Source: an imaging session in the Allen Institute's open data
# Strong gratings quiet most interneurons in one mouse's visual cortex, while a deeper minority responds to fast motion

A stronger picture might be expected to recruit more inhibitory cells. In this patch of primary visual cortex it did the opposite. Four in five interneurons were more active for faint gratings than for strong ones, and a fast, high-contrast grating pushed 82% of all the cells below their starting level.

A small opposing group rose with contrast, and part of it had a sharp anatomy. Its members that responded to fast motion all lay deeper than 200 µm. The two camps were mingled cell by cell, yet cells fluctuated from trial to trial mainly with their own camp. One thing did unite them: when the mouse sat still, a grating could set both pulsing in step four to five times a second.

## The circuit and the experiment

Cortical inhibition comes from several families of cells. Parvalbumin (PV) cells inhibit the cell bodies of excitatory neurons and track local activity. Somatostatin (SST) cells inhibit dendrites and most other interneurons, and respond well to large patterns. VIP cells mainly inhibit SST cells. Further families populate layer 1.

In this six-month-old male mouse, the calcium indicator jGCaMP8s was targeted to all inhibitory neurons. Eight planes, each 400 µm square, were imaged nearly simultaneously at depths from 28 to 348 µm, spanning layer 1 to roughly the top of layer 4. They held 505 cell bodies with a clear signal. Their families are unknown, so every family name attached to them below is a guess.

The mouse had no task. It was free to run, and did so 37% of the time, at a median of 53 cm/s. It saw 1,093 coarse drifting gratings in eight directions, presumably filling the screen, each lasting two seconds and followed by one second of grey. A contrast series (5 to 80%, drifting at 1 Hz) was followed by a speed series (1 to 15 Hz, at 80% contrast). After six minutes of grey screen, both were repeated. On 27 occasions a grating was skipped.

Activity is given as fluorescence above baseline (ΔF/F, in percent). A response is the change from just before a grating to its last 1.5 seconds, in percentage points, or simply points.

## Four in five interneurons prefer the faintest gratings

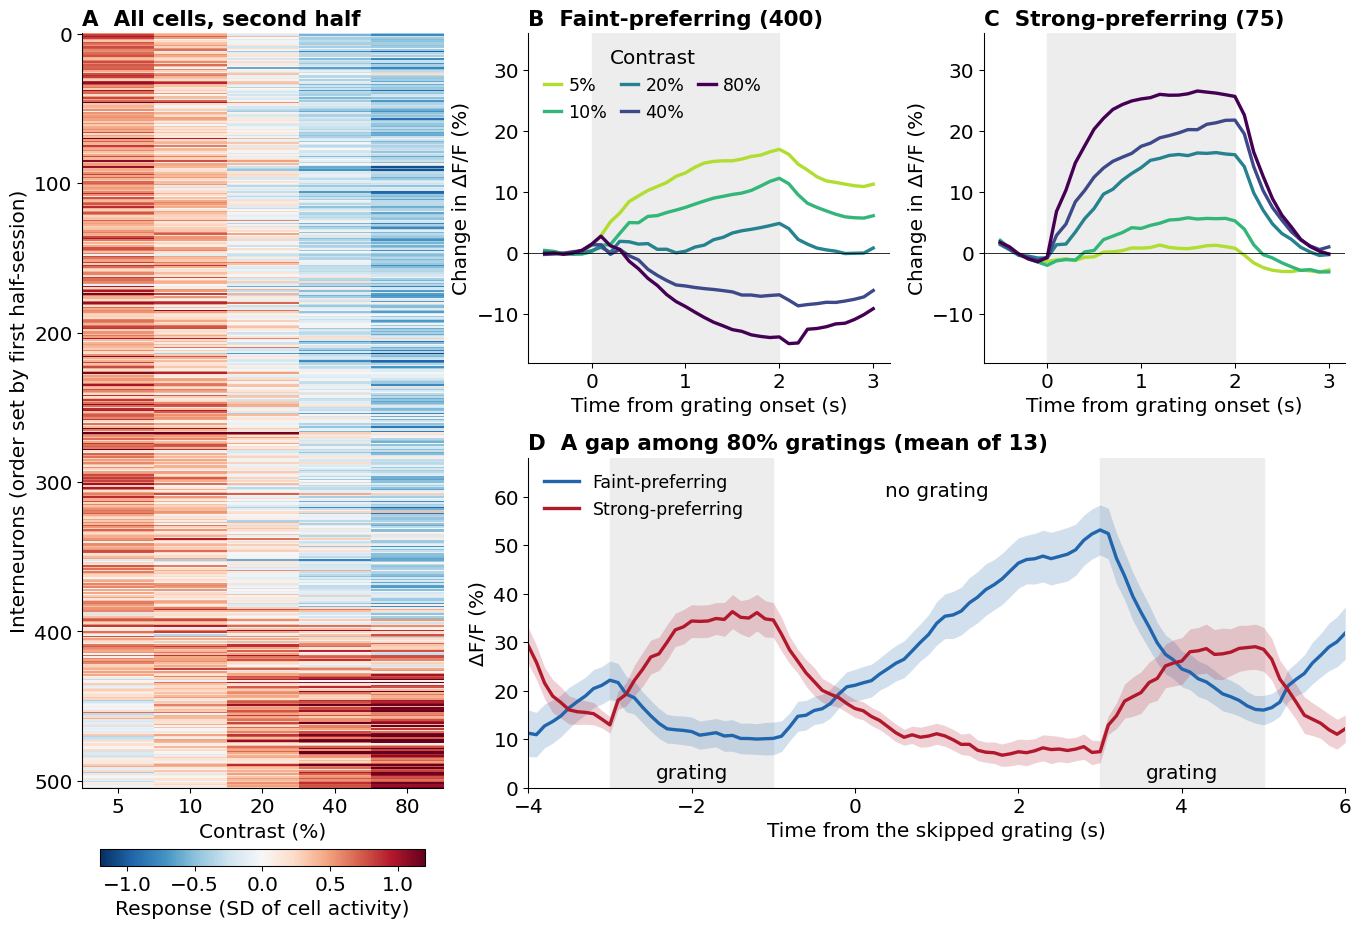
Of the 505 cells, 400 responded significantly more to 5–10% contrast than to 40–80%, and 75 did the reverse. Chance would put about two cells in each camp. The faint-preferring cells gained 14 points at 5% contrast, roughly broke even at 20%, and lost 10 points at 80% (panel B). Their responses to faint and strong gratings parted about 0.2 seconds after onset. The strong-preferring cells mirrored them, climbing from 1 point to 25 (panel C). Faint-preferring cells were the majority in every plane, at 67 to 89%.

The preference was stable. All 366 cells that favoured faint gratings in the first half of the session leaned the same way in the second (panel A). The majority held during running alone (361 cells) and stillness alone (388). It also held whether the glow of surrounding fibres, the neuropil, was left in (425) or subtracted in full (378).

Part of the rise at 5% contrast was merely recovery from the previous grating, because these cells also gained 4 points when nothing was shown. The rest looks like real drive, since 227 of them dimmed again when the faint grating ended. Even so, a 5% grating brought them only to about 43% ΔF/F, close to their level on a steady grey screen, whereas an 80% grating held them at 20%. Their preference therefore mostly reflects suppression by strong gratings.

Other work found this opposition between two families: VIP cells respond at low contrast and are suppressed at high contrast, while SST cells respond at high contrast (Millman et al., 2020). The strong-preferring cells are therefore plausibly SST cells. The surprise is the size of the other camp, since VIP cells are only a minority of interneurons. With briefer, finer gratings of limited size, most interneuron families, including PV cells, are mainly excited (Bugeon et al., 2022).

A likely explanation is that a large, strong pattern recruits SST cells, which turn down the whole local network. Other interneurons would then be inhibited directly and would also lose their excitatory input. Excitatory cells were not recorded, and fewer active interneurons need not mean less total inhibition.

## The majority takes seconds to come back

On a blank screen the faint-preferring cells were far from silent. They averaged 41% ΔF/F during the long grey period, against 31–32% in the contrast series and 13–17% in the speed series, where every grating was strong. At both switches from the contrast series to the speed series, 97% of them dimmed. The same ordering held in the still mouse alone.

When a strong grating ended, these cells began a slow climb. In the following second they regained 4 points after a 1 Hz grating and 16 after a 15 Hz grating, which had pushed them lower. The 13 gratings skipped in the speed series revealed the rest of the climb (panel D above). Activity went from 10% to 21, 34, 46 and 52% over four successive seconds, until the next grating cut it down. The usual one-second gap thus allowed only about a quarter of that rise, although firing may recover sooner than calcium does.

VIP cells are known to ramp up when a familiar, expected image is omitted (Garrett et al., 2020). Here a similar ramp appeared in a far broader population, without any task. It began when the last grating ended and showed no obvious jump when the next was due. Slow release from suppression, perhaps with some rebound, could explain it without any need for expectation.

## Fast motion divides the strong-preferring cells by depth

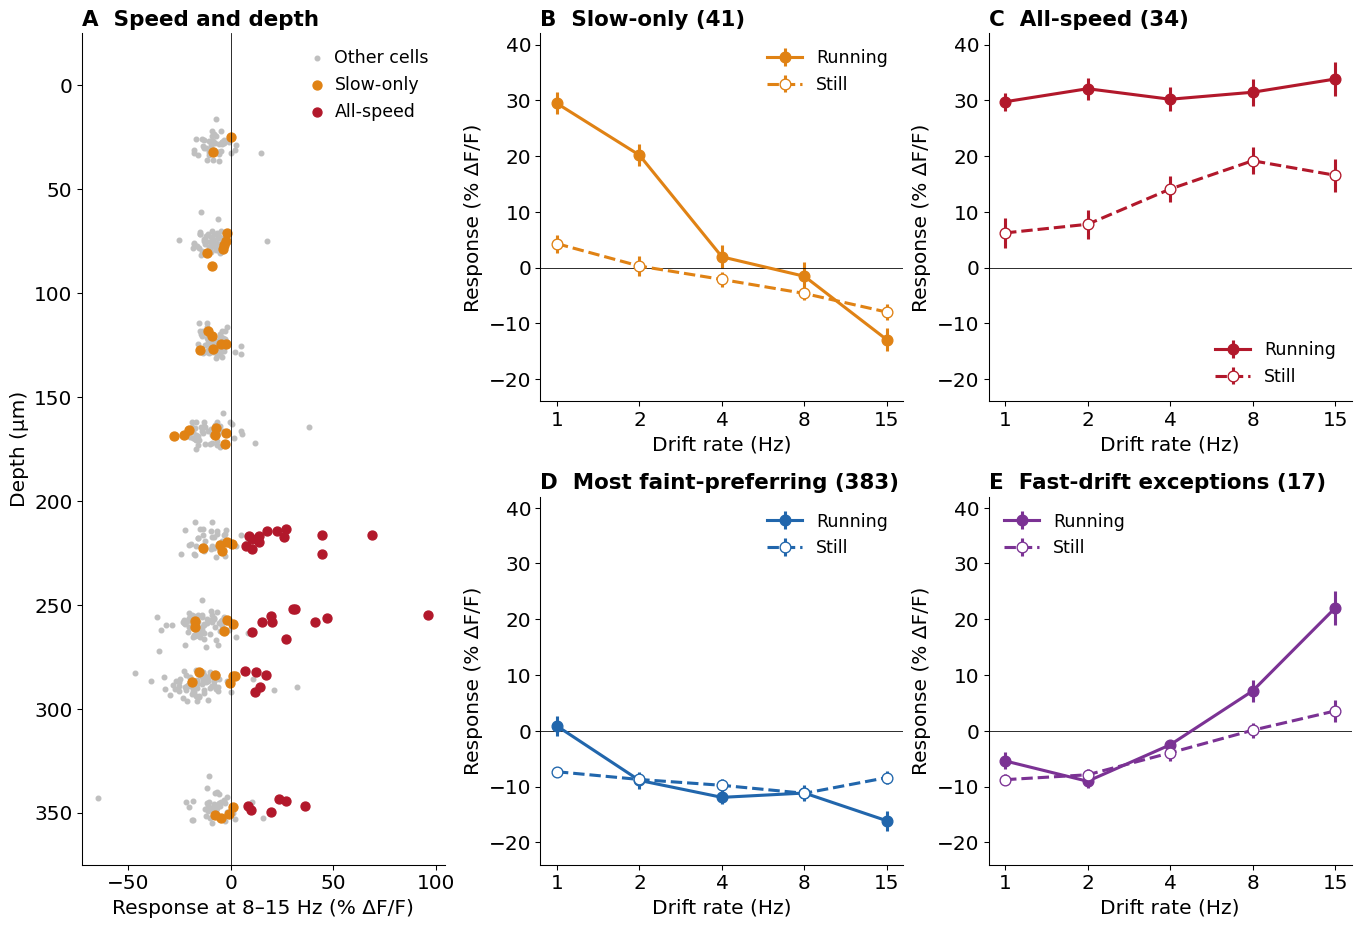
The 75 strong-preferring cells came in two kinds. Forty-one were slow-only cells. They gained 16 points at 1 Hz and nothing at 4 Hz, and at 15 Hz they sank to their grey-screen level. The other 34 were all-speed cells, which gained 18 points at 1 Hz and 24 at 15 Hz. All-speed cells were also quicker to start: a tenth of a second into the strongest grating of the contrast series they had risen 13 points, against 4 for slow-only cells.

Slow-only cells occurred at every depth, 21 in the upper four planes and 20 in the lower four. All-speed cells did not (panel A). There were none among the 233 cells at 167 µm or above, and 34 among the 272 cells at 219 µm or below. They appeared from one plane to the next, making up 13 of the 54 cells at 219 µm.

Either half of the session alone yielded 31 such cells, all deep, and all 31 responded to fast gratings in the other half. Their signal was their own: 32 of the 34 brightened during fast gratings even with the neuropil left in, although the neuropil around every one of them dimmed. The upper and lower planes were imaged by separate beams, but the upper planes could reveal fast responses too, as the exceptions described next show.

The surrounding cells showed no matching border. A 15 Hz grating lowered typical faint-preferring cells by 13 points at both 167 and 219 µm. Their suppression was greatest at 260 and 288 µm, at 18 to 20 points, against 9 to 13 in the other planes.

One guess is that all-speed cells are a deeper SST subtype whose dendrites sample layer 4, where the thalamus delivers fast signals. Slow-only cells would instead pool upper-layer excitatory neurons that favour slow motion. All-speed cells could also be a subset of PV cells, which would suit their quick onset.

## A few suppressed cells reverse at the highest speed

Seventeen faint-preferring cells broke the rule of their camp (panel E). An 80% grating lowered them by 7 points when it drifted at 1 Hz, but raised them by 15 points at 15 Hz. They were scattered from 28 to 348 µm, and 11 lay in the upper four planes. Cells picked for such a fast response in one half of the session repeated it in the other in 32 of 33 cases. The response was much larger during running than stillness, 22 points against 4.

In these cells, suppression by contrast therefore depends on speed. Their speed tuning is roughly the inverse of that of the slow-only cells. They may be inhibited chiefly by slow-only cells, so that a fast grating excites them while leaving their inhibitor idle. No connection was measured.

## Running lifts the two camps in different ways

On the grey screen, running raised the faint-preferring cells from 36 to 55% ΔF/F, and 85% of them took part. It did little for slow-only cells (7 to 9%) and did not raise all-speed cells.

With a grating on the screen, the minority became highly sensitive to running (panels B and C show the speed series). Over both series, the response of slow-only cells to a slow, strong grating grew about fourfold, from 7 to 31 points. That of all-speed cells grew from 15 to 35. The gain appeared in all four blocks, so slow drift of the recording does not explain it. The mouse ran about equally at every contrast and drift rate.

This agrees with reports that running boosts SST responses to large stimuli, although it favours VIP cells in darkness (Dipoppa et al., 2018). Arousal probably raises the majority directly, while amplifying the visual excitation that reaches the minority.

If the minority alone suppressed the majority, its larger response during running should deepen the suppression. For fast gratings the drop did grow, from 8 points to 16 at 15 Hz (panel D), though the cells also started about twice as high. For slow gratings it did not. Over both series, a strong 1 Hz grating lowered the majority by 6 points during running and by 9 during stillness, even though both kinds of strong-preferring cell responded far more. Either running adds enough excitation to compensate at slow speeds, or part of the suppression has another source.

## In the still mouse, gratings set both camps ringing

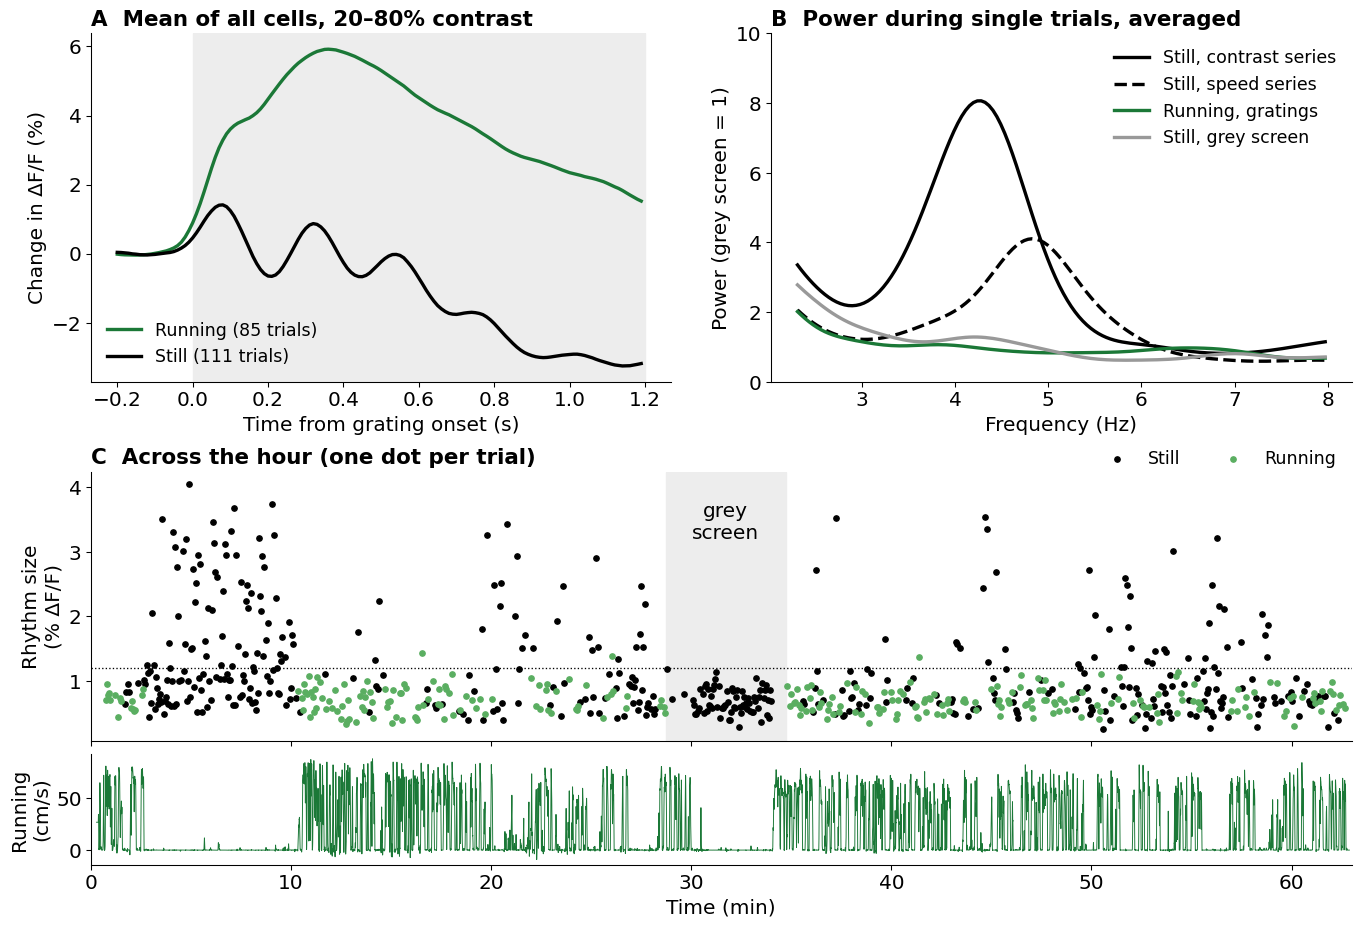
During running, the population answered a grating with one smooth swell. During stillness it rang, with peaks near 0.08, 0.32, 0.54 and 0.74 seconds after onset (panel A). The rhythm ran at 4.3 Hz in the contrast series, where the gratings drifted at only 1 Hz, so the brain was generating it. In the speed series it averaged 4.8 Hz (panel B).

In this session, ringing needed both stillness and a stimulus (panel C). A level reached on just 1% of running trials was exceeded on 134 of 399 still trials, and in none of 72 equally long still stretches of the grey period. It was commonest during one rest of nearly eight minutes early in the session, when 49% of still trials rang, but it recurred on 26% of the others. A 5% grating triggered it on 14% of still trials, and the higher contrasts on 45%. Its frequency rose with contrast, from 3.7 Hz at 5% to 4.5 Hz at 80%.

The rhythm ignored the division between the camps. In all, 401 cells were locked to it, and every one peaked within a quarter cycle of the population. Brain movement should have brightened some cells and dimmed others. The neuropil pulsed too, but with it subtracted in full, 255 cells remained locked, all but one in step. The pulses were weakest at 124 µm, about 1 point in amplitude, and grew both upward, to about 2 points at 28 µm, and downward, to 3.4 points at 348 µm. The neuropil had the same profile and may contribute to it.

In all-speed cells, ringing also marked a weaker sustained response. They gained 6 points from slow, strong gratings on ringing trials, against 19 on other still trials. Slow-only cells responded about equally on both.

Electrical recordings show a 3–6 Hz rhythm in the visual cortex of immobile mice, strongest in layer 4 and proposed as a relative of the primate alpha rhythm (Senzai et al., 2019). It has been tied to the loop between thalamus and cortex (Nestvogel and McCormick, 2022). The ringing here is probably that rhythm. Volleys from the thalamus, which reaches both layer 4 and layer 1, could explain its depth profile and its power to drive opposed cells together.

## Most cells favour the cardinal directions

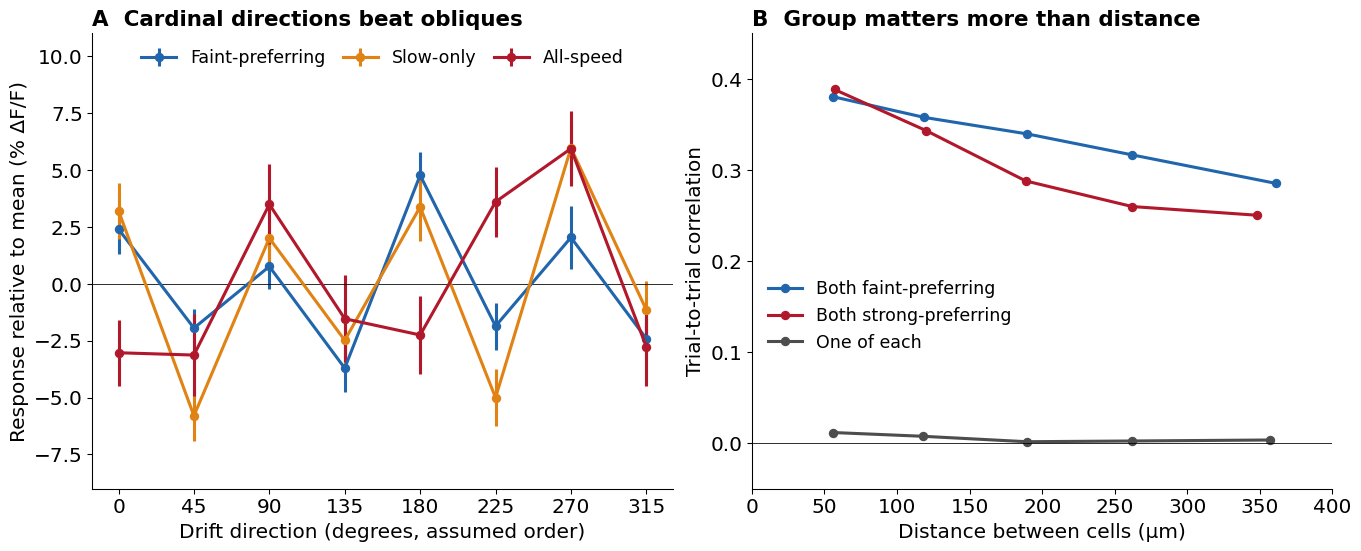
The population's response zigzagged around the compass (panel A). For slow gratings of at least 20% contrast, 314 cells were significantly more active for the four cardinal directions than for the four obliques. Only two showed the reverse. The difference averaged 5 points, half the size of the majority's suppression by a strong grating. It appeared in both halves of the session and in both behavioural states, and vanished at 4 Hz. All-speed cells were the exception: as a group they had no clear cardinal bias, and leaned instead towards upward and downward motion. These direction names assume the standard order of directions.

Single cells were only weakly tuned. Direction accounted for about 3–5% of the response variance in a typical faint-preferring cell and 11% in a slow-only cell. Together, however, the cells identified which of eight directions was shown on 76% of held-out trials.

Mouse visual cortex is known to over-represent horizontal and vertical orientations. Interneurons that pool many excitatory neighbours would average away individual preferences and keep this shared bias. The edges of the screen could also contribute. Notably, faint-preferring and slow-only cells zigzagged in the same sense, which suggests that they share excitation as well as opposing each other.

## Camp matters more than distance

These cells did not fire in rare, isolated bursts. A typical cell produced about six distinct calcium surges a minute, each about 1.7 seconds wide and 50 points high, on top of continuous fluctuation. Such surges are probably bouts of many spikes. Activity was dense: 424 of the 505 cells rose during a 5% grating, recovery included.

Part of the fluctuation was shared, mainly within a camp (panel B). With the effects of stimulus and running set aside, two faint-preferring cells had an average trial-to-trial correlation of 0.32, and two strong-preferring cells 0.29. Mixed pairs averaged 0.00, but they were not independent. Most lay between about −0.2 and +0.2, in a pattern that repeated across the two halves of the session. Distance mattered much less than camp. Faint-preferring pairs fell from 0.38 within 75 µm to 0.29 beyond 300 µm, whereas mixed pairs averaged only 0.01 even as close neighbours.

The camps formed no patches. Two cells in a plane belonged to the same camp 73% of the time when within 50 µm, and 74% of the time when far apart. Nor were the correlations due to cells seen twice, since they were unchanged without the pairs stacked in different planes.

Signs of opposition emerged during running, when the average activity of faint-preferring and all-speed cells correlated at −0.31, against 0.04 in stillness. The sign of such mixed correlations depends on how much neuropil is removed. The average mixed pair moved from 0.12 with the neuropil left in to −0.08 with it subtracted in full, so the gap between camps is firmer than the zero. Each camp probably draws on its own widely distributed input, while common excitation and mutual inhibition may roughly cancel between them.

## What remains open

This is one hour in one mouse. Pupil size was unavailable, so running stands in for arousal, and the focal planes drifted by 10 to 13 µm. The logged grating times ran 20 seconds early and were realigned to the cells' responses, so latencies are uncertain by some tens of milliseconds. Calcium also reports firing unequally across families, and may understate changes in fast-spiking cells. Molecular identification of these same neurons would test the two main guesses: that the faint-preferring majority includes PV cells, and that the border between 167 and 219 µm marks the upper limit of a distinct type of interneuron.

